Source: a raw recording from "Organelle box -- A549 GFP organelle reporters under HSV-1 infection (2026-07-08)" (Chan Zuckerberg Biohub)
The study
Live A549 human lung adenocarcinoma cells, each well carrying one GFP-tagged organelle marker, are imaged uninfected or infected with mCherry-tagged herpes simplex virus 1 (HSV-1) at MOI 3 on a spinning-disk confocal.

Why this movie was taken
It is one of many fields, collected to record organelles, cell form and infection together over time. With this marker there are 32 infected fields (wells B1, C1) and 18 uninfected control fields (wells A1, D1). This field is infected, well C1. Top left: GFP-SEC61B, marking endoplasmic reticulum (maximum projection, which may not span the cells' whole depth). Top right: label-free phase, one plane. Bottom left: the virus's mCherry, which marks infected cells, one plane. Bottom right: Hoechst (DNA), one plane. There are 7 frames, at 0, 3, 6, 9, 12, 15 and 18 h after virus was added; 0.351 µm per pixel. Fluorescence is reduced in size, at gamma 0.7 and fixed contrast; the brightest parts can saturate. Bleaching, drift and focus are uncorrected. Cells can move, divide or detach unseen between frames. The field was not chosen for what it shows, and fields of one well may overlap.

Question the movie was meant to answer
Do the ER marker, cell shape, DNA stain and viral mCherry signal change over 18 h after virus addition, and if so when and in which cells?

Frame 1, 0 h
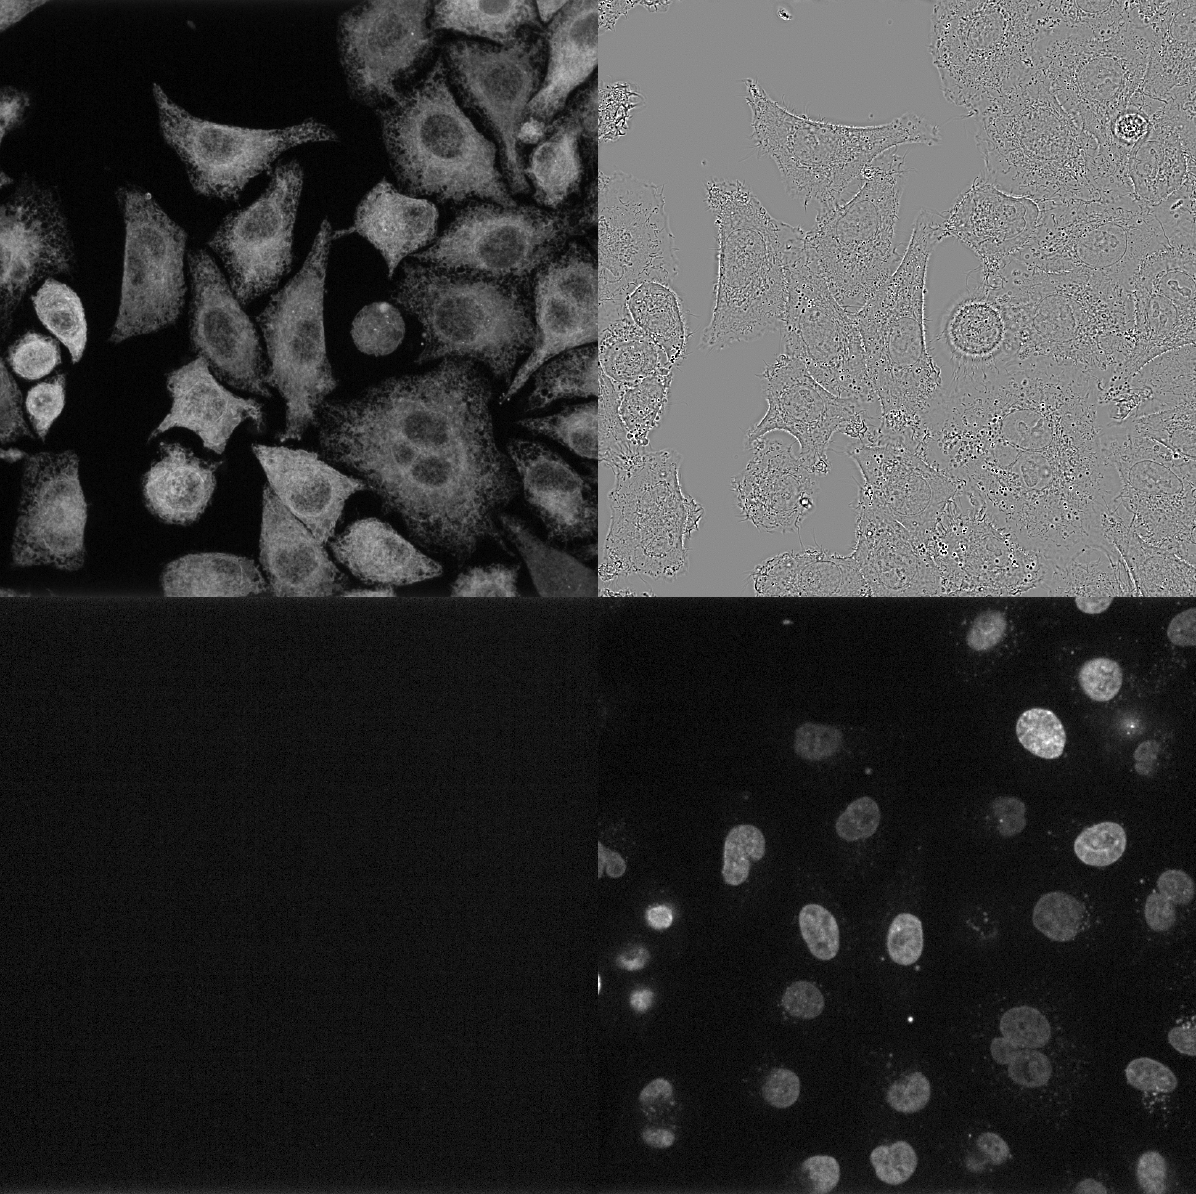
These A549 cells are still working as ordinary lung carcinoma epithelium, with no detectable viral reporter expression. GFP-SEC61B labels a subunit of the Sec61 translocon, the channel through which ribosomes feed secretory and membrane proteins into the ER. In the well-spread cells the ER is dense around the nucleus, where it joins the nuclear envelope, and thins into a lacy network toward the edge, clearest in a large cell with three nuclei.

HSV-1 will test this system from the nucleus outward. From other work, incoming capsids release DNA through nuclear pores, viral genes switch on in sequence, replication compartments displace host chromatin, and new capsids leave through the nuclear envelope while viral glycoproteins are made at the ER. The mCherry should therefore report viral gene expression, with a lag after entry; its absence now does not show that cells are uninfected.

Most nuclei are smooth ovals with textured chromatin, and most cells are flat and attached. Some are already abnormal: a cluster of small cells has compact, Hoechst-bright nuclei and strong ER signal, and one sphere has only faint DNA specks in this plane, so it may be dying or its nucleus may lie out of focus. These predate any plausible viral effect and set the baseline.

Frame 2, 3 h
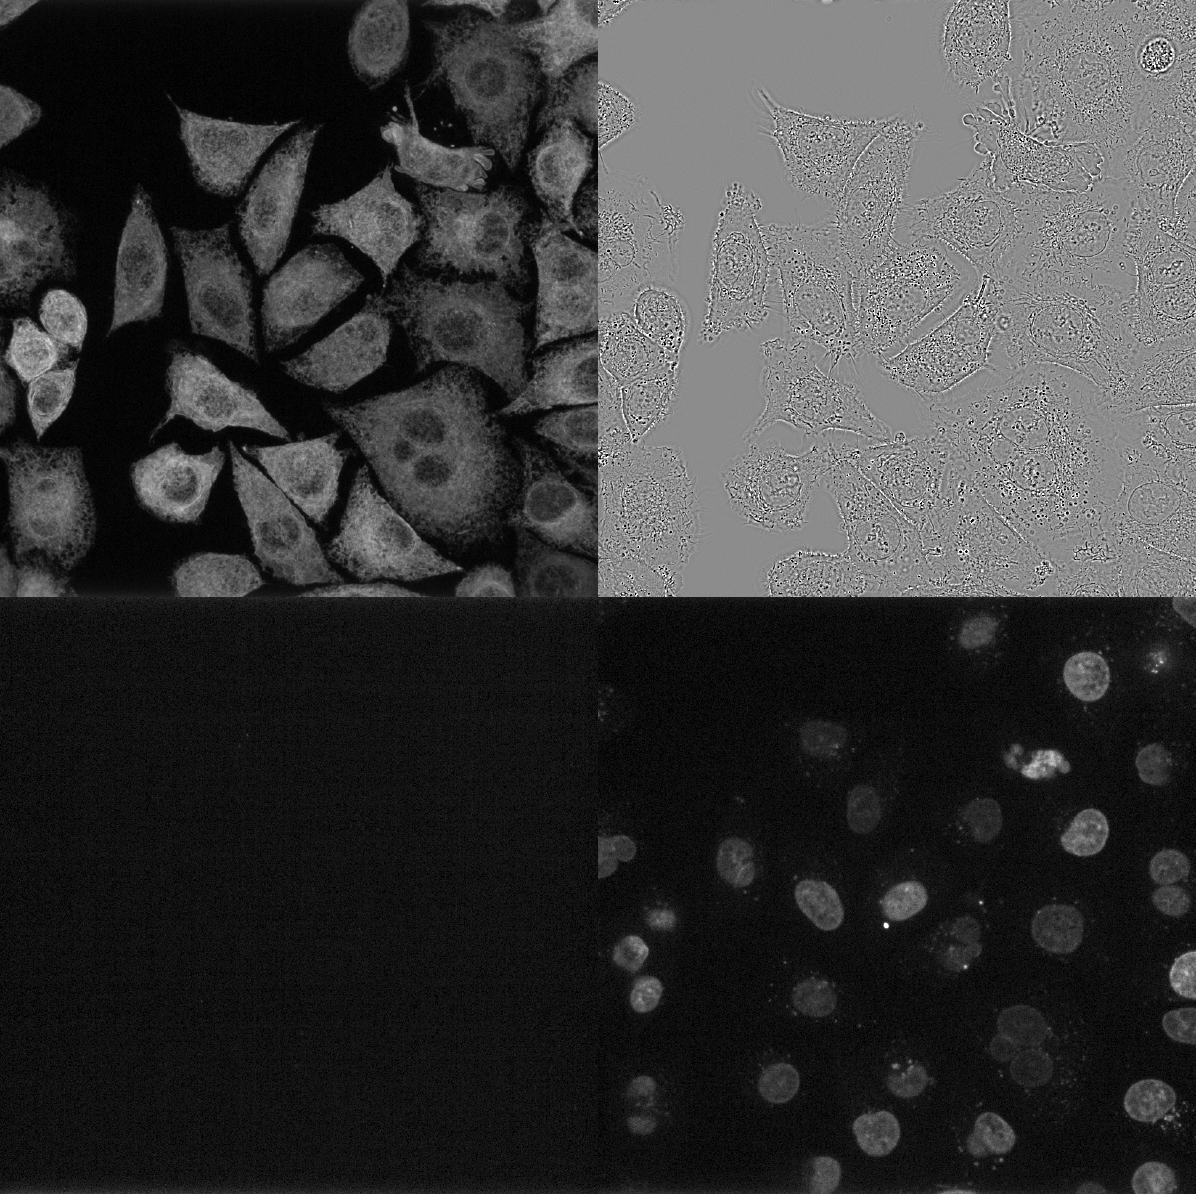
The cells keep crawling and reshaping with no detectable mCherry. Viral proteins can be made by 3 h in other HSV-1 infections, so the reporter may be late or still too faint, and this silence does not exclude infection. Most cells, including the trinucleate one, keep a lacy ER and smooth nuclei, and together they still cover as much of the substrate as at 0 h.

One well-spread cell collapses. Its ER is now squeezed into a shrunken body with blunt protrusions, and its nucleus, the most Hoechst-bright of the large nuclei at 0 h, has become one dense, irregular mass with small satellite clumps. Apoptosis would look like this, but so would a cell that has entered a defective, blebbing mitosis with unevenly gathered chromosomes; one frame cannot separate them. Without mCherry, viral, spontaneous and Hoechst or light-induced causes all remain possible.

The isolated sphere is gone, and beside its former position lies a flat cell with a faint, lobed nucleus. It probably settled and spread, so my suggestion that it was dying now looks less likely, although detachment and replacement by a neighbour cannot be excluded. The small clustered cells also persist, arguing against imminent death.

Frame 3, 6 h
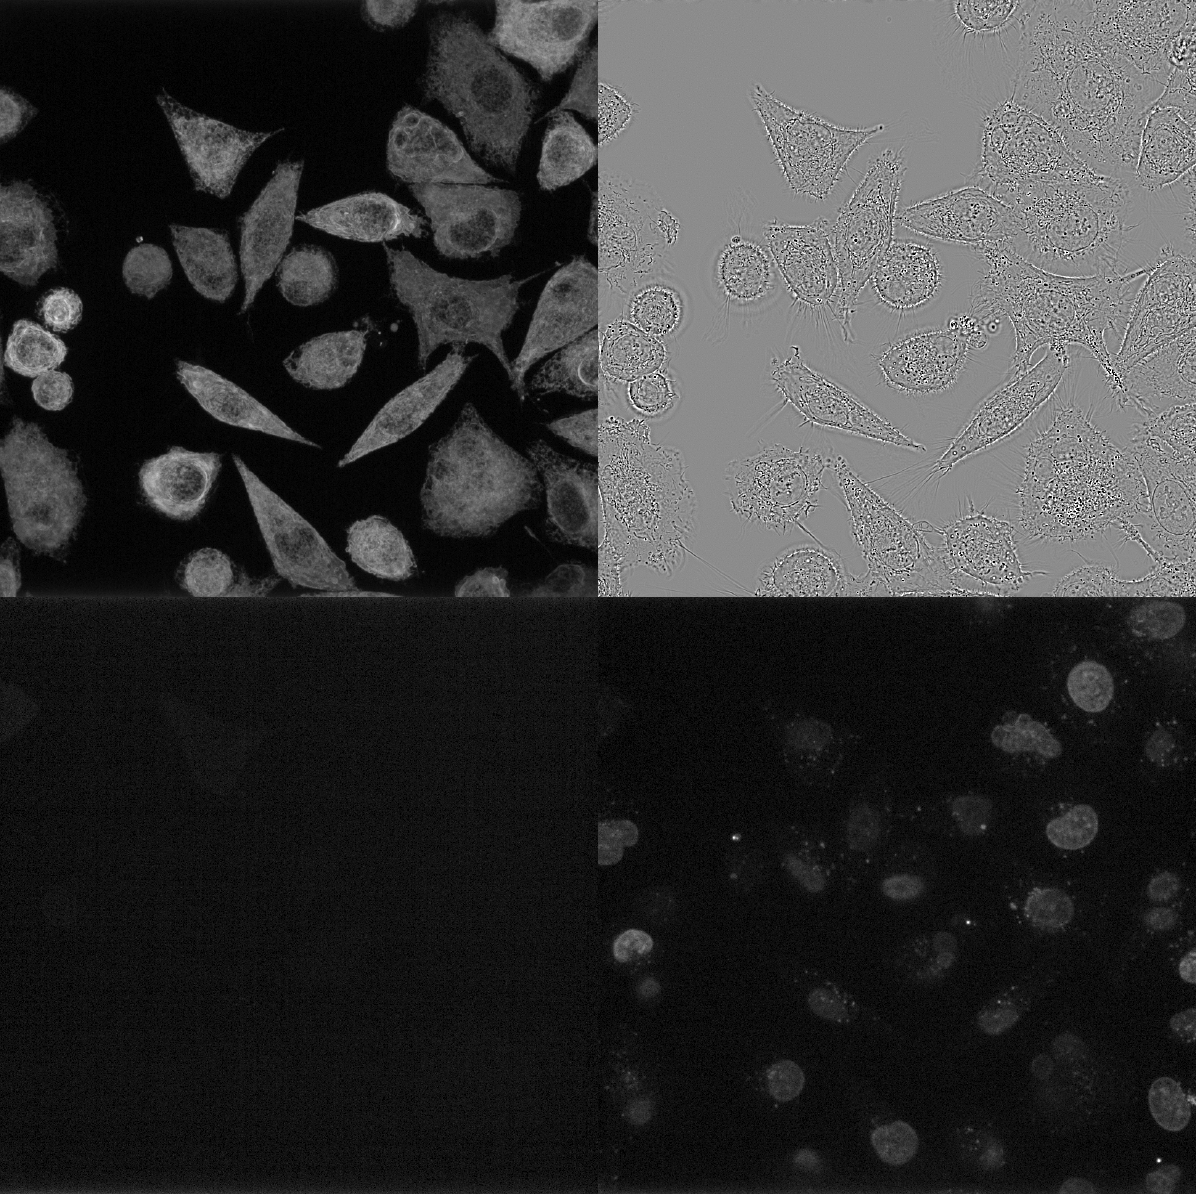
The first cells now make detectable viral product, while much of the population retracts. Very faint mCherry fills the triangular cell beside the open space, a cell at the field's edge and one of the small clustered cells. Fainter still, just above background, are the trinucleate cell, a central rounded cell with a lobed nucleus and the cell at the upper edge, so viral expression has begun in at least six cells.

Across the field, flat cells pull in to spindles, stars or spheres, leaving fine retraction fibres in phase; the area covered by cells falls from 57% to 42%. The trinucleate cell also contracts, and its lacy ER margin condenses into a denser body; its fainter nuclei may simply have left the Hoechst plane. Most retracted cells lack mCherry. Yet cells in uninfected wells keep their area or spread further over these hours, so the retraction probably belongs to infection, with the reporter lagging behind it. In other work viral ICP0 dismantles microtubules (PMC2882321), while pUL7-pUL51 stabilises focal adhesions (PMC5215335); this movie reports neither.

The cell that collapsed at 3 h probably survived: a spread cell with a lobed nucleus and ER wrapped around its lobes now occupies its place. That favours abnormal mitotic exit over apoptosis, although replacement is possible.

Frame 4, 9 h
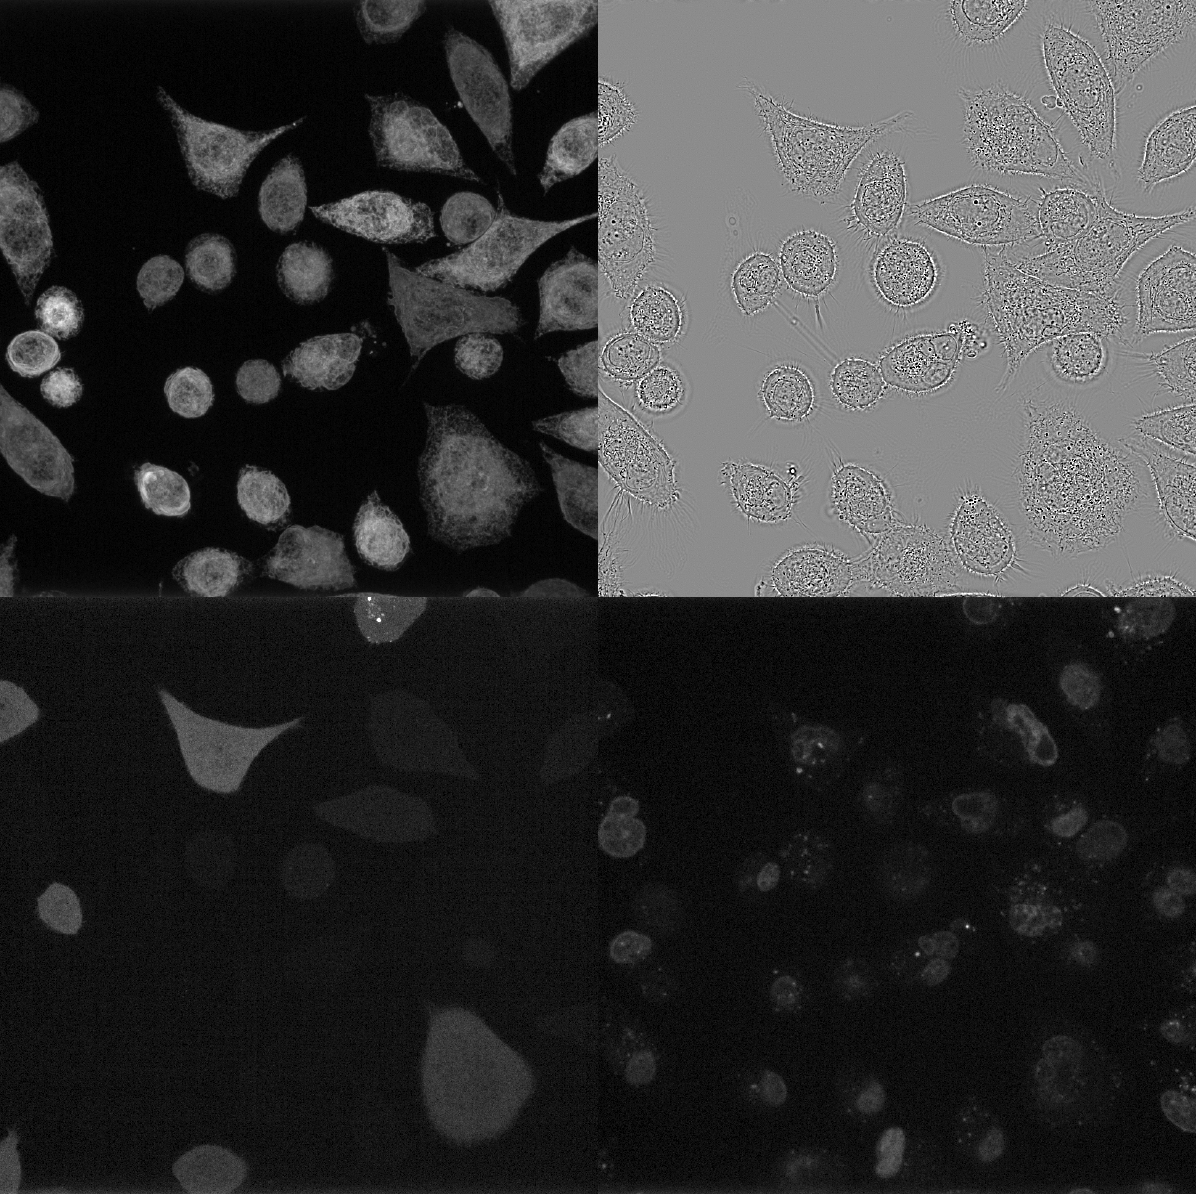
Viral expression accelerates, and host chromatin begins to rearrange. mCherry climbs steeply in the triangular, edge and clustered cells and in the large multinucleate cell, which was barely above background at 6 h. mCherry now marks about a third of the cell-covered area. Newly faint cells suggest an asynchronous start, perhaps from differences in genome dose or host state.

In several mCherry-positive cells, including the faint spindle and lobed-nucleus cells, DNA now outlines the nuclear rim around a dim interior. That fits growing replication compartments pushing chromatin outward, as seen elsewhere when ICP4-marked compartments enlarge (PMC6832731), though a single Hoechst plane and no compartment marker leave this unproven here.

Several 6 h spindles have become small spheres or ovals, most with little or no mCherry, while the triangular and multinucleate cells stay spread. Reporter level therefore does not predict rounding within the field, although uninfected fields show no such wave. The multinucleate cell keeps a lacy ER margin and about its 6 h area.

SEC61B shows no general ER collapse despite strong viral expression. One compact cell without mCherry gathers it into a bright crescent and blob beside the nucleus, so local ER condensation can occur without detectable reporter.

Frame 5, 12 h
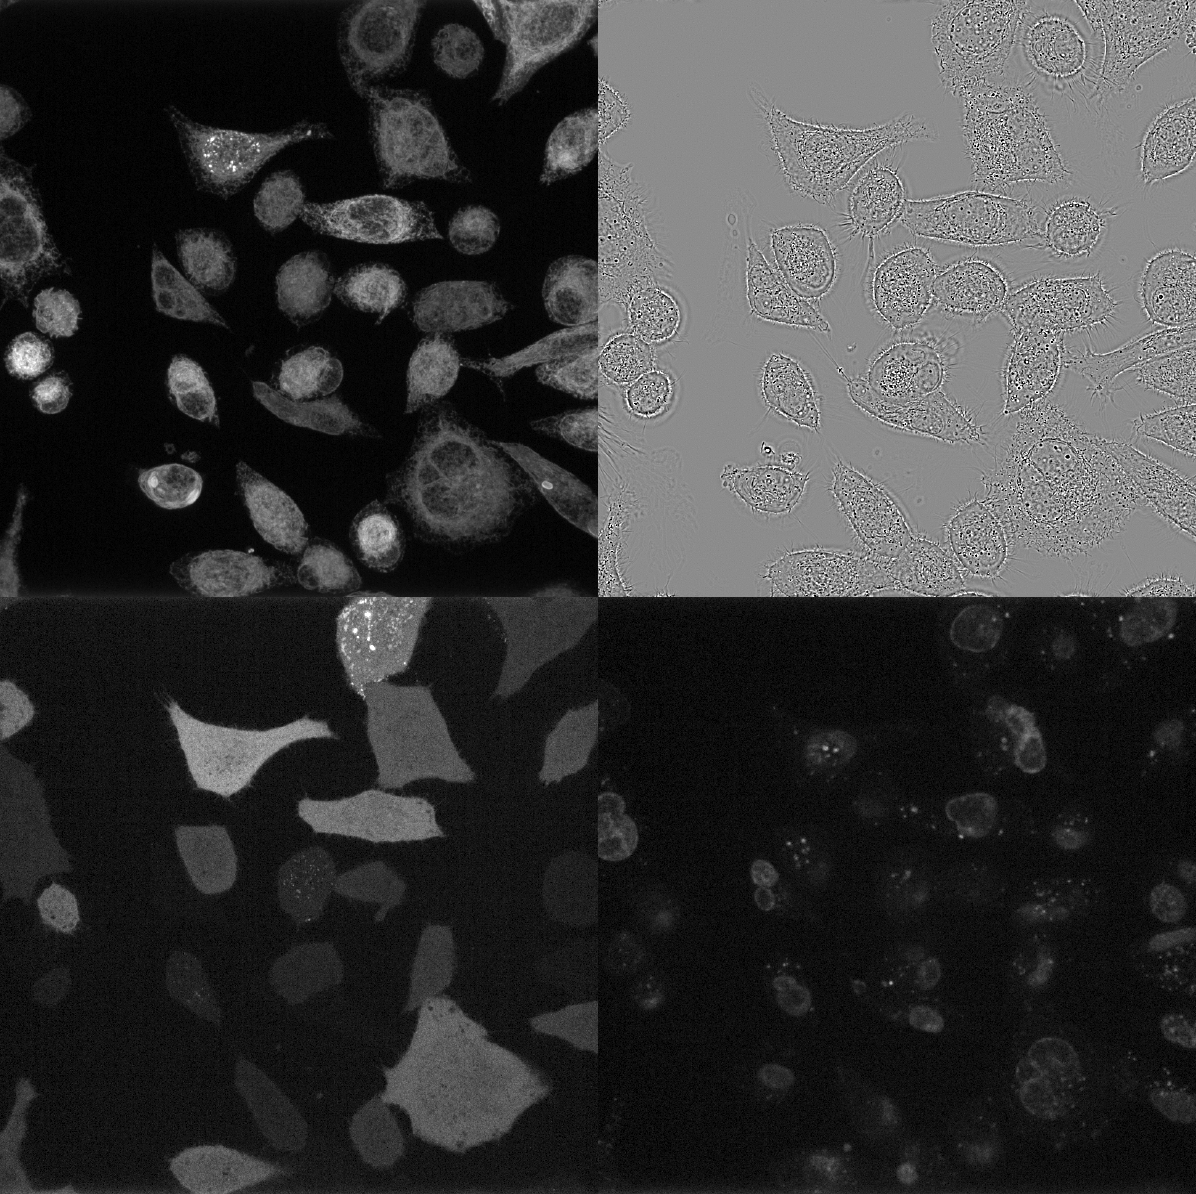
Viral expression now spreads through much of the population, from about a third to three quarters of the cell-covered area, and the rounding proves partly reversible. mCherry rises in the spindle and lobed-nucleus cells and appears in many previously negative neighbours, consistent with staggered infections. Several spheres regain elongated, attached shapes, some while mCherry increases, so rounding was not simply a step toward death. Some round or compact cells still lack detectable mCherry.

The triangular cell, an early expressor, now gathers SEC61B into bright puncta around or over its nucleus. Its ER may be clustering or stacking under viral protein and membrane production, but GFP aggregation is possible. This is not yet a general response: the multinucleate cell, at about half the triangular cell's mCherry, keeps a lacy ER that now clearly outlines its nuclei, and the upper-edge cell, at about four fifths, also lacks puncta. In the compact mCherry-negative cell, SEC61B condenses further into two large bodies beside the nucleus, a different form that viral load, as reported here, does not explain.

Rim-like DNA in the multinucleate and spindle cells strengthens the case for chromatin displacement. In the cell at the upper edge, mCherry puncta multiply within a diffuse signal; these may be lysosomal or aggregated reporter, and cannot be identified as virions.

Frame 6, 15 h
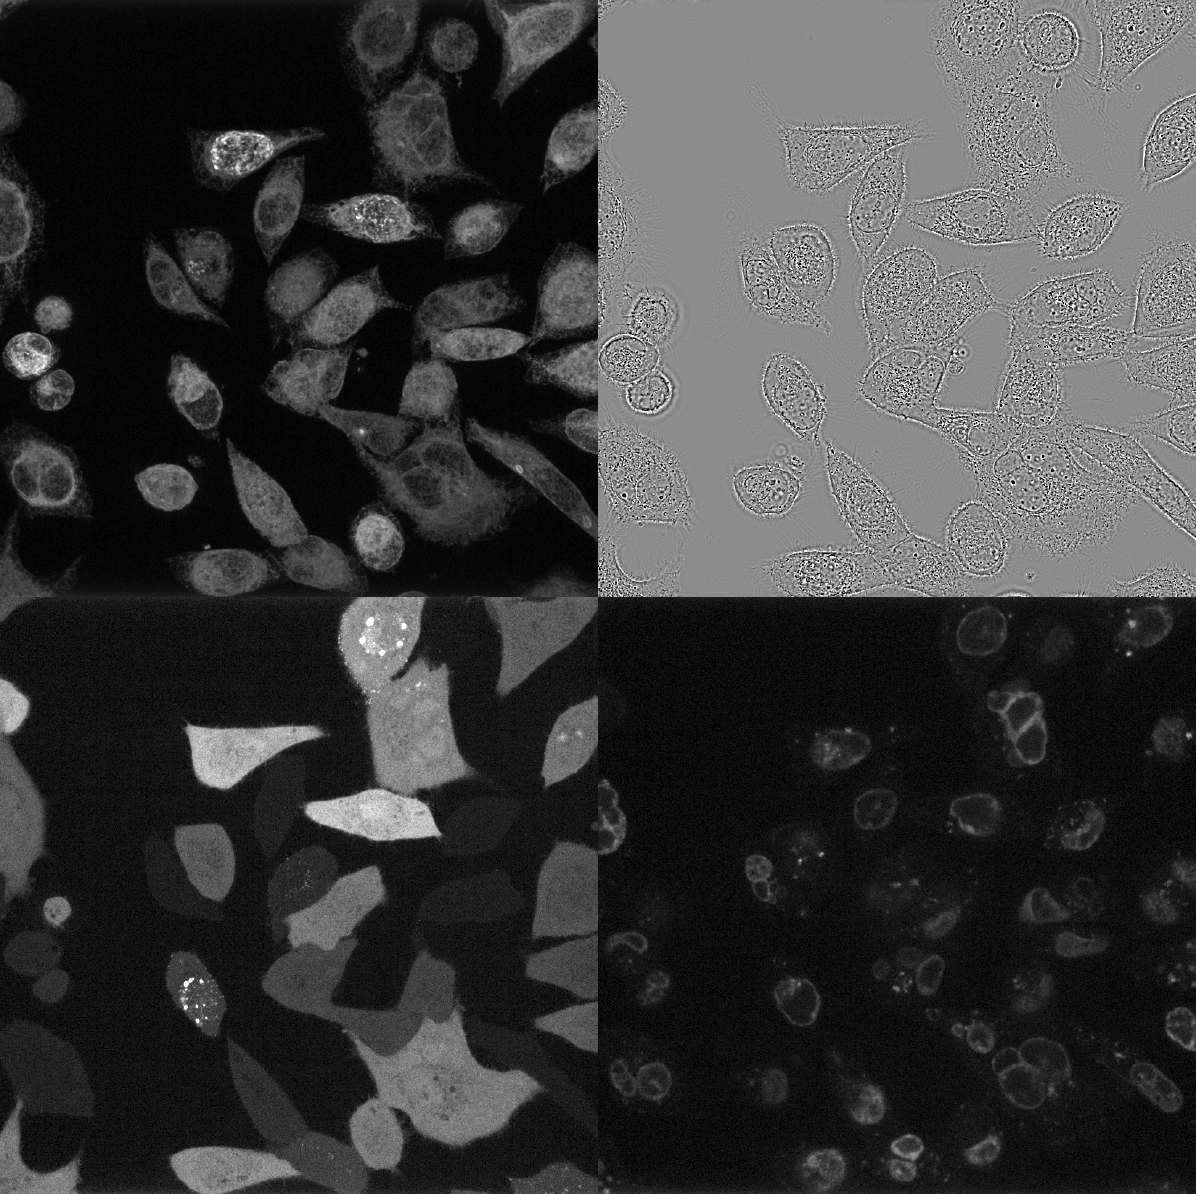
Viral expression is now nearly field-wide, and two infected neighbours may already share cytoplasm. In the central group, a rounded cell and the thin cell beside it had clearly different mCherry at 12 h, the thin one barely detectable. They now carry almost the same level with no step between them and no clear border in phase. Fusion would equalise a soluble reporter this way; their SEC61B still differs, so the ER has not mixed, and independent rises to the same level remain possible.

The ER change spreads. In the spindle cell, SEC61B goes from a reticular pattern to bright perinuclear clumps as mCherry climbs, the triangular cell's puncta become denser, and a few puncta start in a moderate expressor beside a thin neighbour. The upper-edge and lobed-nucleus cells, both strong expressors, keep a reticular ER, so reporter level alone does not decide it. The compact mCherry-negative cell has lost its large SEC61B bodies: that condensation was reversible.

Former spheres now lie elongated and attached with faint mCherry. DNA rims sharpen, most clearly in the lobed-nucleus cell, whose nuclei also exceed its cytoplasm in mCherry; flatter cells bring more nuclei into the Hoechst plane, so some of this spread may be focus. In the upper-edge cell, small mCherry puncta give way to fewer, larger ones, and an oval cell gains similar bodies, probably by aggregation or lysosomal accumulation.

